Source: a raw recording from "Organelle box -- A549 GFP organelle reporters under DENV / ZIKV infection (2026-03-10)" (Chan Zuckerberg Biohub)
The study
Live A549 human lung adenocarcinoma cells, each well carrying one GFP-tagged marker (NPM1, H2BC21, ACTB, SLC3A2 or G3BP1), were imaged in 3D every 6 h on a spinning-disk confocal in two uninfected wells, a Dengue-infected well and a Zika-infected well. The collection allows organelle markers and cell shape to be compared over time with and without infection.

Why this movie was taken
It is one field of an uninfected control well (A5), one of 29 control fields with this marker; it was not chosen for what it shows and may be uneventful. Left: GFP-tagged G3BP1, listed as a stress granule marker, as a maximum projection that may not span the whole cell depth, shown with gamma 0.7 and fixed contrast; the brightest parts can saturate. Right: label-free phase, one plane, reconstructed from brightfield. Both panels are grey and show the same field. Scale 0.353 µm per pixel. Only 4 frames, at 0, 6, 12 and 18 h after the first, so cells can move, divide or detach unseen between frames. No virus was added to this well. There is no correction for bleaching, drift or focus. Fields of one well may overlap.

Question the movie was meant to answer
Without virus, how do the distribution and brightness of G3BP1, and the number, shape and position of the cells, compare across the 18 h, and does anything change?

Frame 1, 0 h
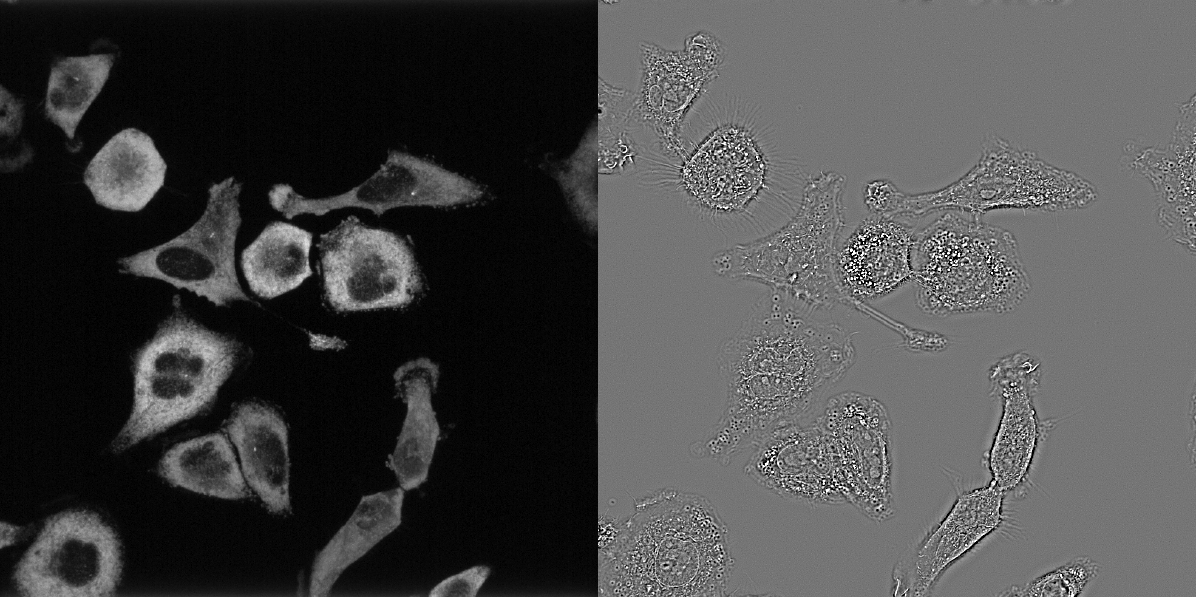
These A549 cells show no stress-granule response: they hold G3BP1 dissolved through the cytoplasm and largely out of the nucleus, which appears as a dark oval in the flat, spread cells. G3BP1 binds RNA. In other work, when translation initiation stalls and mRNAs leave ribosomes, it condenses with that untranslated RNA into stress granules [PMC10830107], and Zika virus, a flavivirus, hinders their assembly under added stress [PMC6613768]. This virus-free well shows how much G3BP1 and cell shape vary on their own over 18 h.

No cell carries the many large, bright cytoplasmic foci of a full stress response; only one or two tiny puncta stand out in a few cells, mostly close to the nucleus, too few to call stress granules with confidence. Brightness differs between neighbours, probably through both expression level and thickness, since rounded cells pile more cytoplasm into the projection.

The sparse cells have room to move. Several are stretched, with thin processes that could be leading or trailing; one frame cannot tell. One rounded cell, about 28 µm across, is ringed by fine retraction fibres in phase, so it has pulled in from a wider footprint. It could be entering mitosis or just loosely attached; its dim, blurred centre does not settle which. One large cell has a nucleus split into about four lobes, or several nuclei, suggesting an earlier faulty division, and the broad cell carries a small round G3BP1-poor body beside its main nucleus, perhaps a micronucleus. Two slender cells touching end to end may be recent daughters.

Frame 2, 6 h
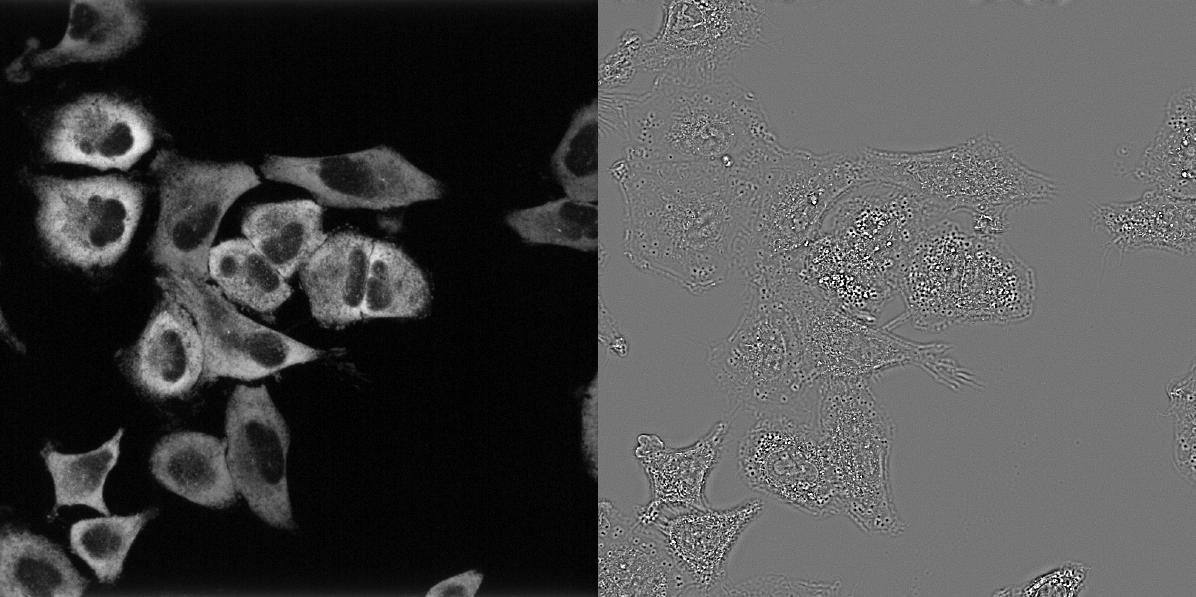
The control cells are proliferating and migrating, with G3BP1 still dispersed in their cytoplasm. The rounded cell with retraction fibres has been replaced by two flattened cells lying side by side, both with lobed nuclei, so mitotic rounding is now the better reading. The compact bright cell and its broad neighbour have each probably divided too: a pair occupies each site, the latter with elongated nuclei parallel along a straight shared border, and both of its cells hold refractile granules like those of the broad cell. The divisions themselves fell between frames.

Small G3BP1-poor circles lie beside the nucleus in one compact daughter (about 6 µm wide), one daughter of the broad cell and the upper daughter of the rounded cell. They could be micronuclei, lobes joined to the main nucleus out of view, or vacuoles. The broad cell already had such a body before dividing, so not every one need come from these divisions. The four-lobed nucleus is no longer recognisable; a nearby cell has a single curved nucleus, but its identity is uncertain.

A wedge-shaped cell now reaches a splayed, fibrous tip to where the angular cell's thin process ended at 0 h. If it is the same cell, it has moved out along that process. The slender pair has left its site, and two angular cells appear elsewhere, but six-hour gaps prevent linking them. Only rare tiny puncta persist, so neither probable division nor migration is accompanied by lasting stress-granule assembly at these time points.

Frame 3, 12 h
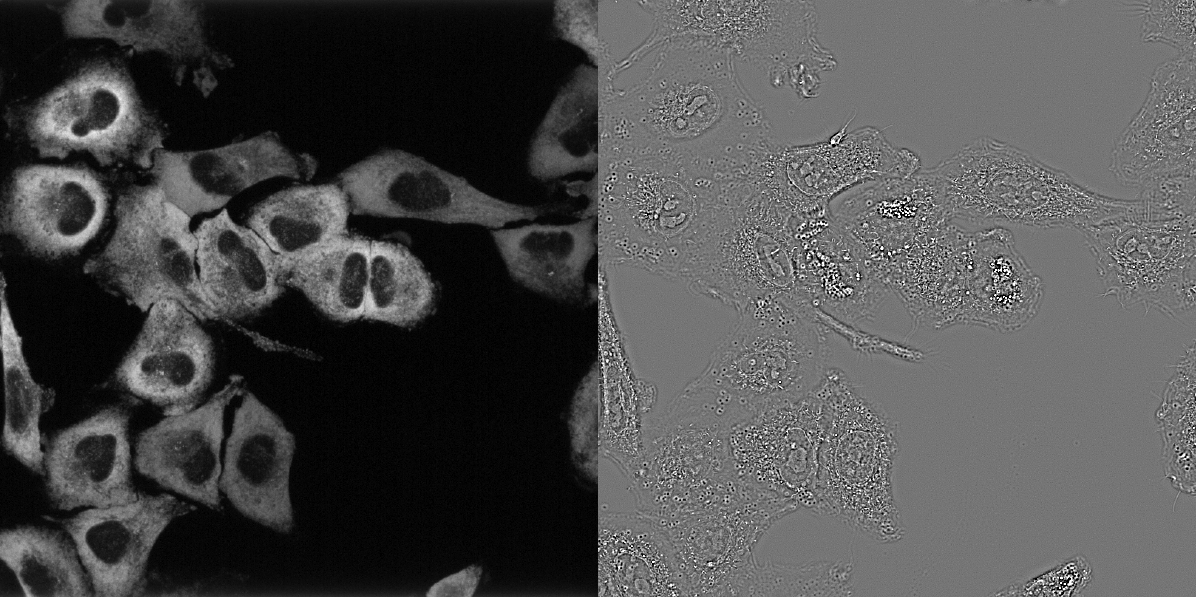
The control cells keep spreading and migrating without assembling stress granules, and G3BP1 stays dispersed. The two cells left after mitotic rounding have stayed neighbours, and their nuclei look less lobed. The lower one is a smooth crescent, hollow toward a dense patch of organelles. In the upper one the small circle has become a lobe of the main nucleus, with its own nucleolus-like body in phase. This fits nuclear reshaping after division, though a turned nucleus could look similar. The compact daughter no longer has a separate small circle, but its nucleus is bilobed. That favours nuclear material over a vacuole, now touching or overlapping the main nucleus. Some notches are only apparent: the wedge-shaped cell's nucleus looks two-lobed by G3BP1 but is a plain ellipse in phase, so overlying cytoplasm can carve the outline.

The wedge-shaped cell has probably reversed polarity: its nucleus lies about 40 µm back, near where the angular cell's nucleus was at 0 h, a broad edge faces the other way, and a thin process remains where its tip pointed, probably a trailing tail anchored by old adhesions. One cell may therefore have gone out and returned. The two small angular cells have flattened and enlarged, as recent daughters might.

The pair with parallel nuclei has become unequal: refractile granules, present in both at 6 h, are now clustered in one cell and sparse in the other. Because both had them after the probable division, later loss or dispersal in one cell is likelier than unequal inheritance. One cell also shows a few puncta in its nuclear notch, too small and local for a full stress response.

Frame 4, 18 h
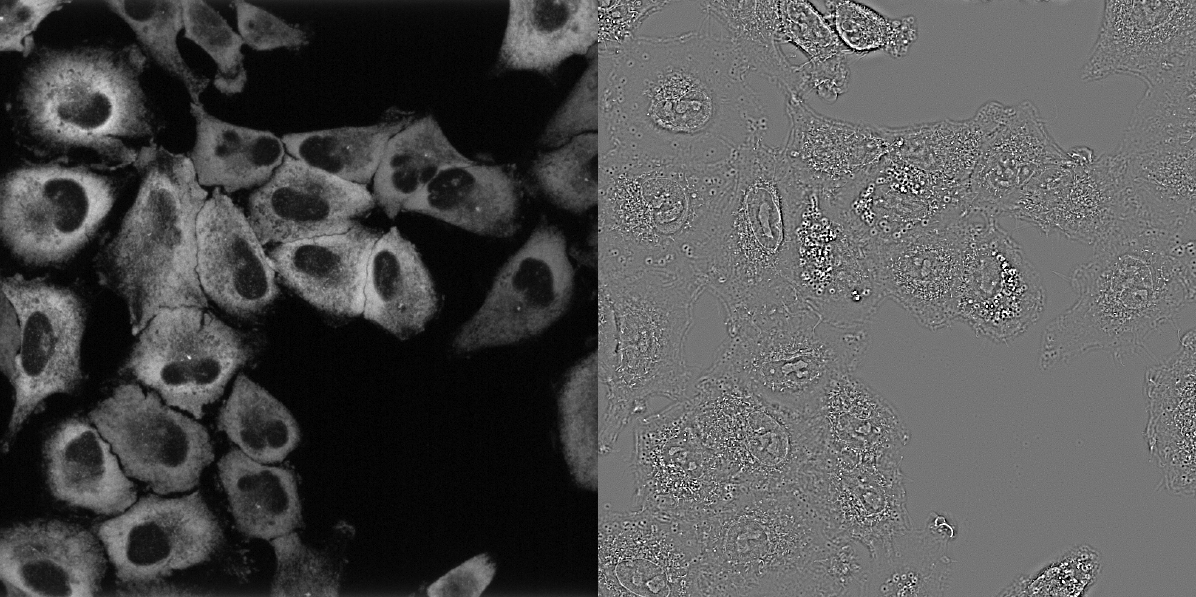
The uninfected cells keep proliferating and packing into a more continuous sheet, with G3BP1 still dispersed. Two small, closely apposed cells sit where one angular cell lay, and four cells, each with its own border, occupy the place of the dim cell and its long neighbour. Divisions probably explain both, though movement between frames could contribute. Two of the four have irregular nuclei: one shows a large dark body plus two small ones, the other several lobes and a separate piece, as missegregation could leave, though overlying cytoplasm may cut up the outline. Two slender, phase-bright cells have also appeared, touching, at the top margin; they may be new daughters or arrivals.

The pair with parallel nuclei has matured unequally: one nucleus has turned and moved far from the shared border, its centre now about 17 µm away, while the other has shifted only a few micrometres. The border remains, as expected when daughters re-spread and recentre their nuclei. The refractile granules stay in the cell whose nucleus moved least and are almost gone from its partner.

The wedge-shaped cell has lost its thin trailing process and elongated along a neighbour, supporting the tail-retraction reading. The teardrop cell has spread against it along a narrow seam. The lower daughter of the rounded cell keeps a crescent nucleus, its hollow still facing the organelle-rich patch.

The puncta in the teardrop cell's nuclear notch have given way to one brighter spot. It is not unusual: several other cells, including three of the four new ones, each carry a similar single spot near the nucleus, where the centrosome often lies. Across these four time points, growth and crowding produced no widespread stress-granule response.

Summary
These A549 cells keep G3BP1 dispersed in the cytoplasm and largely outside the nucleus while they divide, migrate and form contacts. In other work, G3BP1 condenses into stress granules when stalled translation leaves mRNA untranslated [PMC10830107]; no cell here shows that full response at any sampled time.

At 0 h the cells are sparse, and one rounded cell is held by retraction fibres. By 6 h two flattened cells occupy its place, and pairs replace the compact and broad cells, so at least three divisions probably fell in the first gap. By 12 h the daughters have spread, and a probable wedge-shaped migrant has moved back about 40 µm, leaving a thin trailing process that is gone by 18 h. The parallel nuclei of one pair lie close to their shared border at 6 and 12 h; by 18 h one has moved far from it and the other slightly. Also by 18 h, four cells stand where two dim ones were and two where one angular cell was, probably through further divisions. Division and migration into the field both probably contribute to the crowding.

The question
The movie answers yes for cell number and cover, and only partly for G3BP1. All four frames show diffuse cytoplasmic G3BP1; bright compact foci number only one to five per frame, as in other control fields (2 to 10), whereas the same count reaches 36 to 144 in three infected fields by 18 h. Cells often differ strongly in brightness. Total signal roughly doubles as cells accumulate, while average brightness within cells falls about 9%, with falls of 15% in two other control fields. Spreading into thinner sheets, bleaching, focus and expression could each contribute, so concentration is not measured.

Cell number rises from roughly 16 at 0 h to about 30 at 18 h, counting cells cut by the edge, and cells with their halos cover about 39, 46, 60 and 71% of the field in phase. About 30% of the substrate is still open. Rounded and slender cells at 0 h mostly give way to broader, contacting cells by 12 and 18 h, and many change position. One small cell at the bottom margin stays put, so large stage drift is unlikely. Brief granules, exact division times and several lineages remain unknown, and one field cannot represent all controls.

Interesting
1. Refractile granules fill the compact and broad cells at 0 h and both cells of each pair at 6 h. In the parallel-nuclei pair they are clustered in one cell at 12 h and almost absent from the other by 18 h; both compact daughters keep theirs. Loss or dispersal in one sister after division is therefore likelier than unequal partition. They could be lipid droplets, lysosomes or lamellar bodies; identity and lineage are uncertain. Use neutral-lipid and lysosome dyes with minute-scale lineage tracking.

2. Nuclei often look notched or lobed, including both daughters of the rounded cell, and small separate G3BP1-poor bodies lie beside several, one already at 0 h. Segregation errors or nuclear deformation are possible, but some outlines mislead: one nucleus that looks two-lobed by G3BP1 is an ellipse in phase, probably because cytoplasm above or below it enters the projection. In the upper daughter the small lobe holds a nucleolus-like body, so it is probably nuclear. Image H2B and lamin through mitosis.

3. Single bright puncta sit near the nucleus in several cells, and more stand out at 18 h. In one nuclear notch a few puncta at 12 h are followed by one brighter spot at 18 h, probably in the same cell. A small granule or an aggregate near the centrosome is possible; confidence is low. Test with poly(A) RNA, TIA1, p62 and pericentrin staining, plus cycloheximide, which is expected to dissolve stress granules.

